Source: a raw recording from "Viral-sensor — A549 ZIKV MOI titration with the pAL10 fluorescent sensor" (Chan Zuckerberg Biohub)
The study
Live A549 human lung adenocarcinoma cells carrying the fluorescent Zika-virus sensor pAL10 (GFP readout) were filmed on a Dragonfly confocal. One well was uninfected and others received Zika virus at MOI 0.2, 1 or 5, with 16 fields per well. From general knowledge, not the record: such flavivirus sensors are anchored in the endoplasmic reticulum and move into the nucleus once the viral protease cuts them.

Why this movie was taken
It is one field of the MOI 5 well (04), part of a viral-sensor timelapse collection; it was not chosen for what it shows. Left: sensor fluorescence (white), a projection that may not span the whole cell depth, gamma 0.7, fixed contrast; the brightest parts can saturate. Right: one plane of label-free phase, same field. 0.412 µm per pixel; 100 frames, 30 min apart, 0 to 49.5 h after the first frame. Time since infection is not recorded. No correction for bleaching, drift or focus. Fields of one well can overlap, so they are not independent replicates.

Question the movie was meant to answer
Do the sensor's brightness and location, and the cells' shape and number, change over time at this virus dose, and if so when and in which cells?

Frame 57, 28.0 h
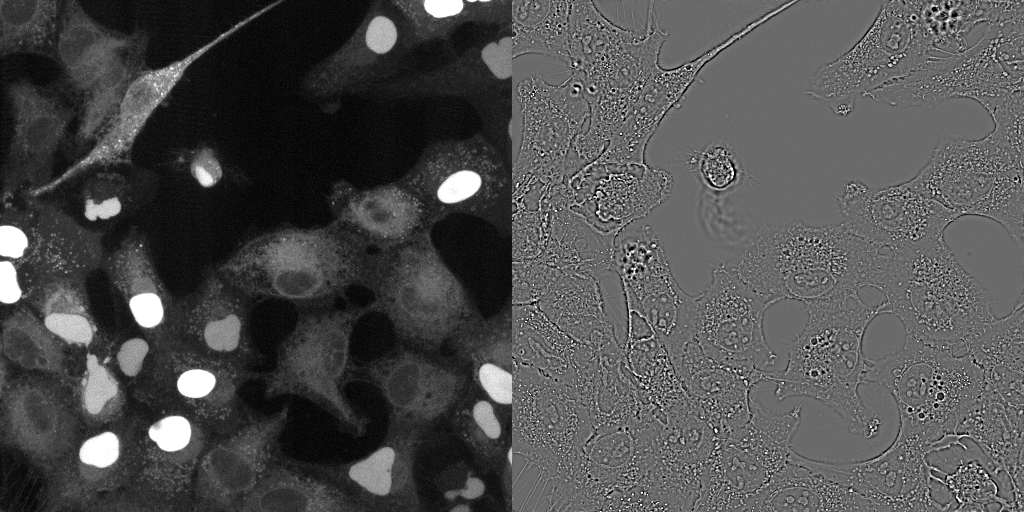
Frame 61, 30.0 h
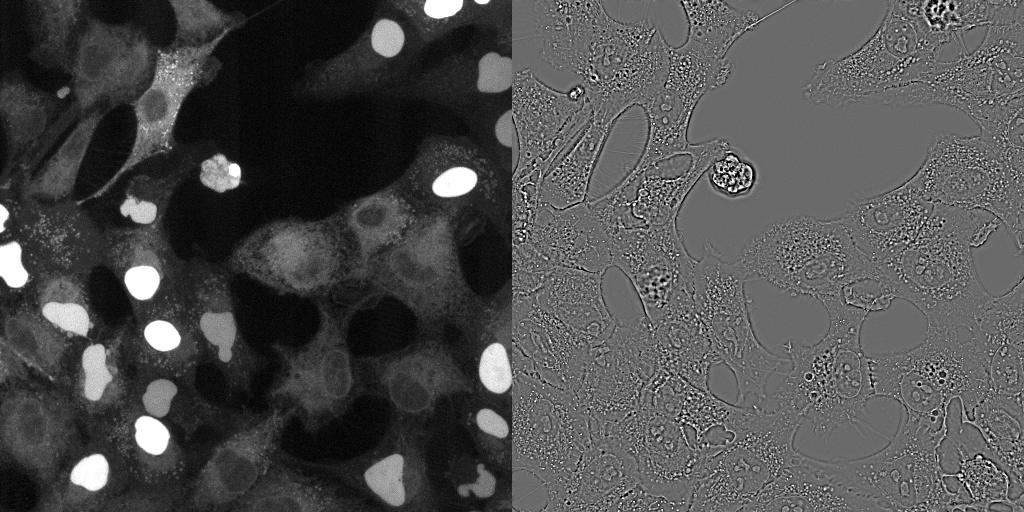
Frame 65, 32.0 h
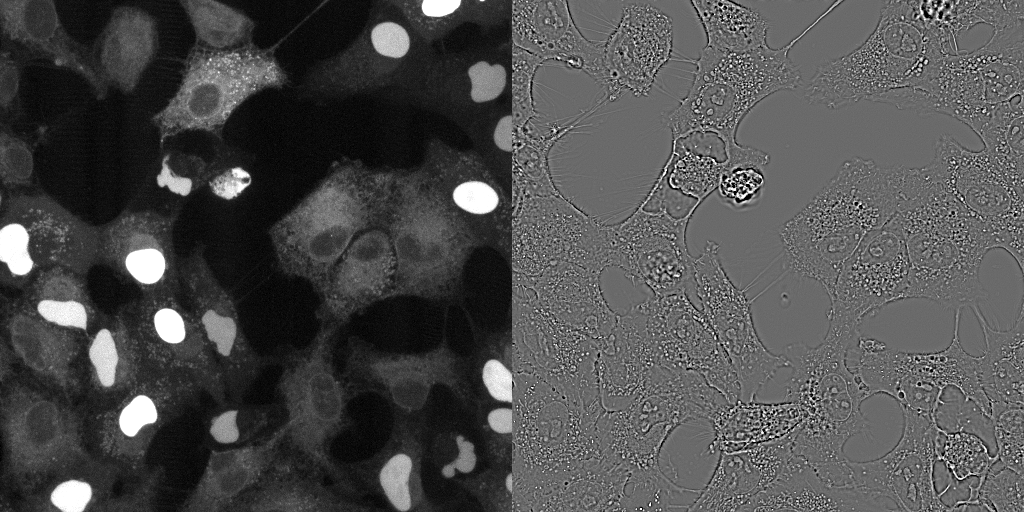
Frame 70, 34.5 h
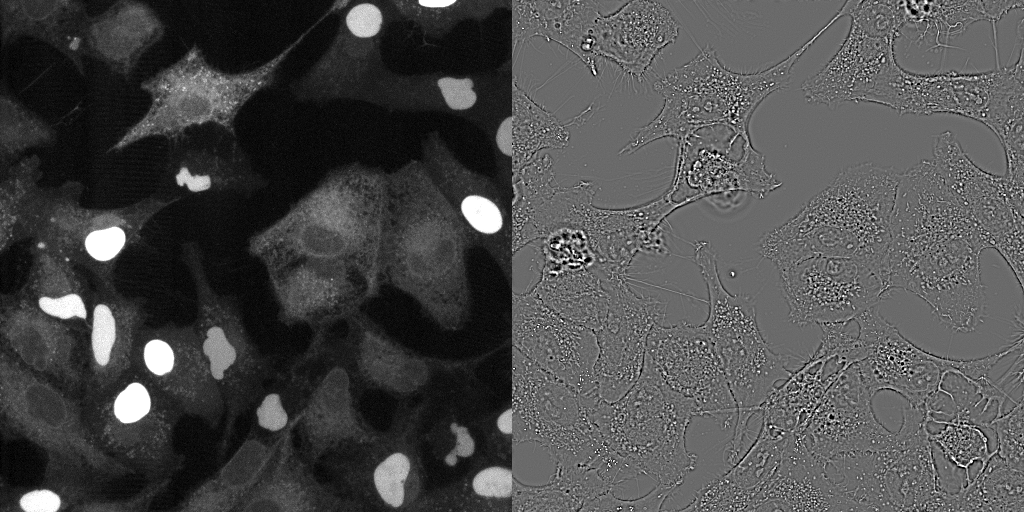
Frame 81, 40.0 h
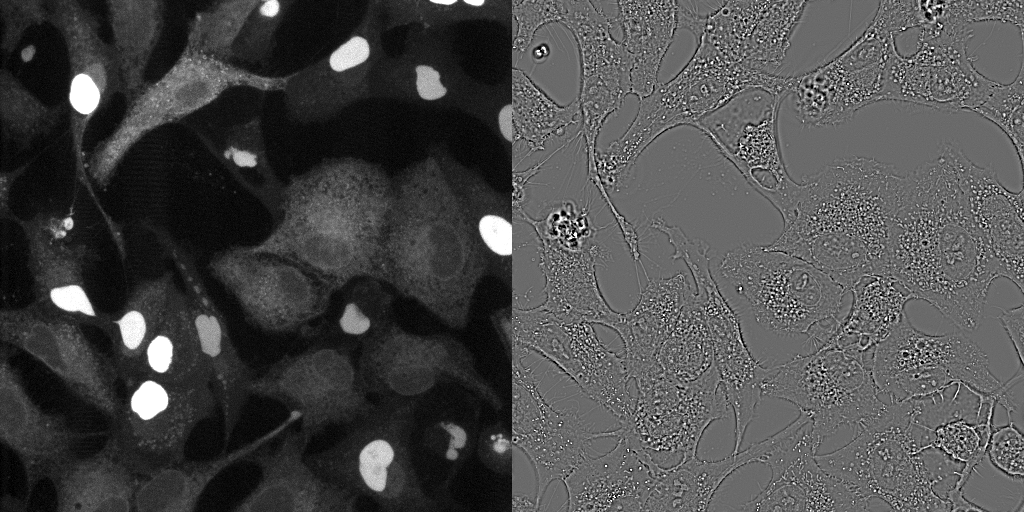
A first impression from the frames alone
A GFP-filled nuclear bridge between infected sisters lasts about 23 h without snapping. Seen: after a positive cell divides (GFP disperses at 24 h, knobbly lobes at 25 h), a thin GFP strand joins the two nuclei by 26.5 h. Both nuclei become teardrops pointing at each other, and the strand is still there at 49.5 h while neighbours crawl and die. The sisters also come to similar brightness after starting unequal. Established: chromatin bridges can keep nucleoplasm continuous. Inference: GFP may exchange between the daughters through an intact envelope tube, so two infected cells could share one nuclear compartment. The unusual part is that the bridge persists and its envelope seems sealed. Whether the virus caused it is unknown.

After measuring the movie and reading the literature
A thread links two sister nuclei, then fades
In one of two followed divisions of infected lung cells, the daughter nuclei stayed joined by a hair-thin fluorescent thread for about 12 hours, perhaps 18, but it was not detectable at the end of the film, which resembles the known behaviour of ordinary chromosome bridges.

What could not be tested comes first. There is no DNA or envelope marker, no photobleaching, and uninfected nuclei are mostly unlabelled. The identity of the thread, any GFP flow through it and any viral cause are therefore inferred or open. The claim rests on one pair; of two divisions of sensor-positive cells that I found and followed, one left a thread.

What is seen: at 24-25.5 h the nuclear GFP of one cell disperses, the cell rounds up and two daughters re-form bright nuclei. From 26.5 h a hair-thin line joins the nuclei and moves with them; later both nuclei point toward each other. The line stands above random cytoplasmic paths in most frames to about 37 h and, pooled, through 38.5 h.

The claim of 23 h fails. At 39-41 h the line is not separable from background. At 41.5-45 h it is weakly present when frames are pooled, and faint by eye. At 45.5-49.5 h it is at the null in 9 of 9 frames. Artificial threads show the limit: strong ones would usually have been found, weak ones would not. The safe lifetime is about 12 h, possibly 18.5 h; I cannot say whether it broke or only thinned.

The brightness argument for exchange is inconclusive. By mean intensity the sisters start near equal, cross and move apart. By summed intensity in the stricter mask they approach equality, as the first reader said; in the looser mask they barely change. Late values are clipped.

The best explanation is an ordinary chromatin bridge filled by nuclear GFP. The main rival is a cytoplasmic remnant of cytokinesis: phase shows cytoplasm joining the daughters after the thread fades, but the early thread is about twice as bright as its surroundings and ends on the nuclei. A projection could overlay a line from another depth, but this one stays attached as the nuclei move.

Published work makes this ordinary. Bridges often outlast mitosis (PMC4718638), with a median lifetime near 10 h (PMC7347108). Zika raises abnormal mitoses in neural progenitors (PMC5180086), so a viral role is conceivable, but one event cannot show it, and the other positive division, in field_0_4_000000, had none. No second thread was found in five movies by a scan of limited sensitivity.

In short: a real thread in one sister pair, shorter-lived than claimed, probably of a known kind.

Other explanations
1) Cytoplasmic/midbody remnant of cytokinesis carrying sensor: about 17%. For: a ribbon of cytoplasm joins the daughters and outlasts the thread; no envelope marker. Against: the early thread is about twice as bright as the cytoplasm beside it and ends on the nuclei. Untested by marker.
2) Nuclei drawn out by crowding or traction plus a chance bright line or membrane fold: about 5%. Against: the thread follows the nuclei over about 25 frames and beats random paths.
3) Artefact: about 3%. A projection can lay a bright line at another depth over the gap, and clipping hides late nuclear brightness; against, the line stays attached while the nuclei move and is far below clipping.
4) Virus-induced bridge: shares the appearance of the best explanation and cannot be separated from it here; the other positive division lacked one.

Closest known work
Nearest: PMC7347108 (passages opened). Same - chromosome bridges persist into interphase, median lifetime about 10 h by several induction methods (18 h without SUN1/SUN2), and break under actomyosin force. Differs - GFP-BAF marker, induced bridges, no virus. What is left as new: only that a flavivirus-protease sensor appears to reveal one in an infected A549 cell.
PMC4718638 (passages opened): most anaphase bridges persist beyond mitosis into early G1; differs - vHMEC, PtK1, HeLa, no virus.
PMC8160109 (passages opened): review of bridge fates.
PMC5180086 (passages opened): Zika raises abnormal mitoses in neural progenitors (at least 500 mitoses per condition); the passages seen report laggards, micronuclei and multipolar spindles, not lasting bridges.
PMC5303270 (title/abstract only): Zika, centriolar foci and spindle positioning.
PMC9640912 (passages opened): same class of protease-released NLS reporter; passages seen do not describe bridges.

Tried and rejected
First tracking seeded both sisters on one nucleus, redone. A null from other bright neighbours was unsuitable because touching nuclei inflate contrast and was replaced by random cytoplasmic paths. A first linked-pair scan gave no output. The rerun found the main pair only at frames 54-61, so it misses fainter threads; it found nothing at MOI 5 elsewhere or uninfected, and its hits in the MOI 0.2 field came from a threshold that also takes bright ER; one was inspected and was bright cytoplasm, the others were not. The mitosis finder gave three events, two real and one false pairing, and none in the MOI 0.2 field; it was not run on the uninfected field. My first version said flatly that the sisters do not converge; a check shows that this depends on the mask, and I withdraw it.

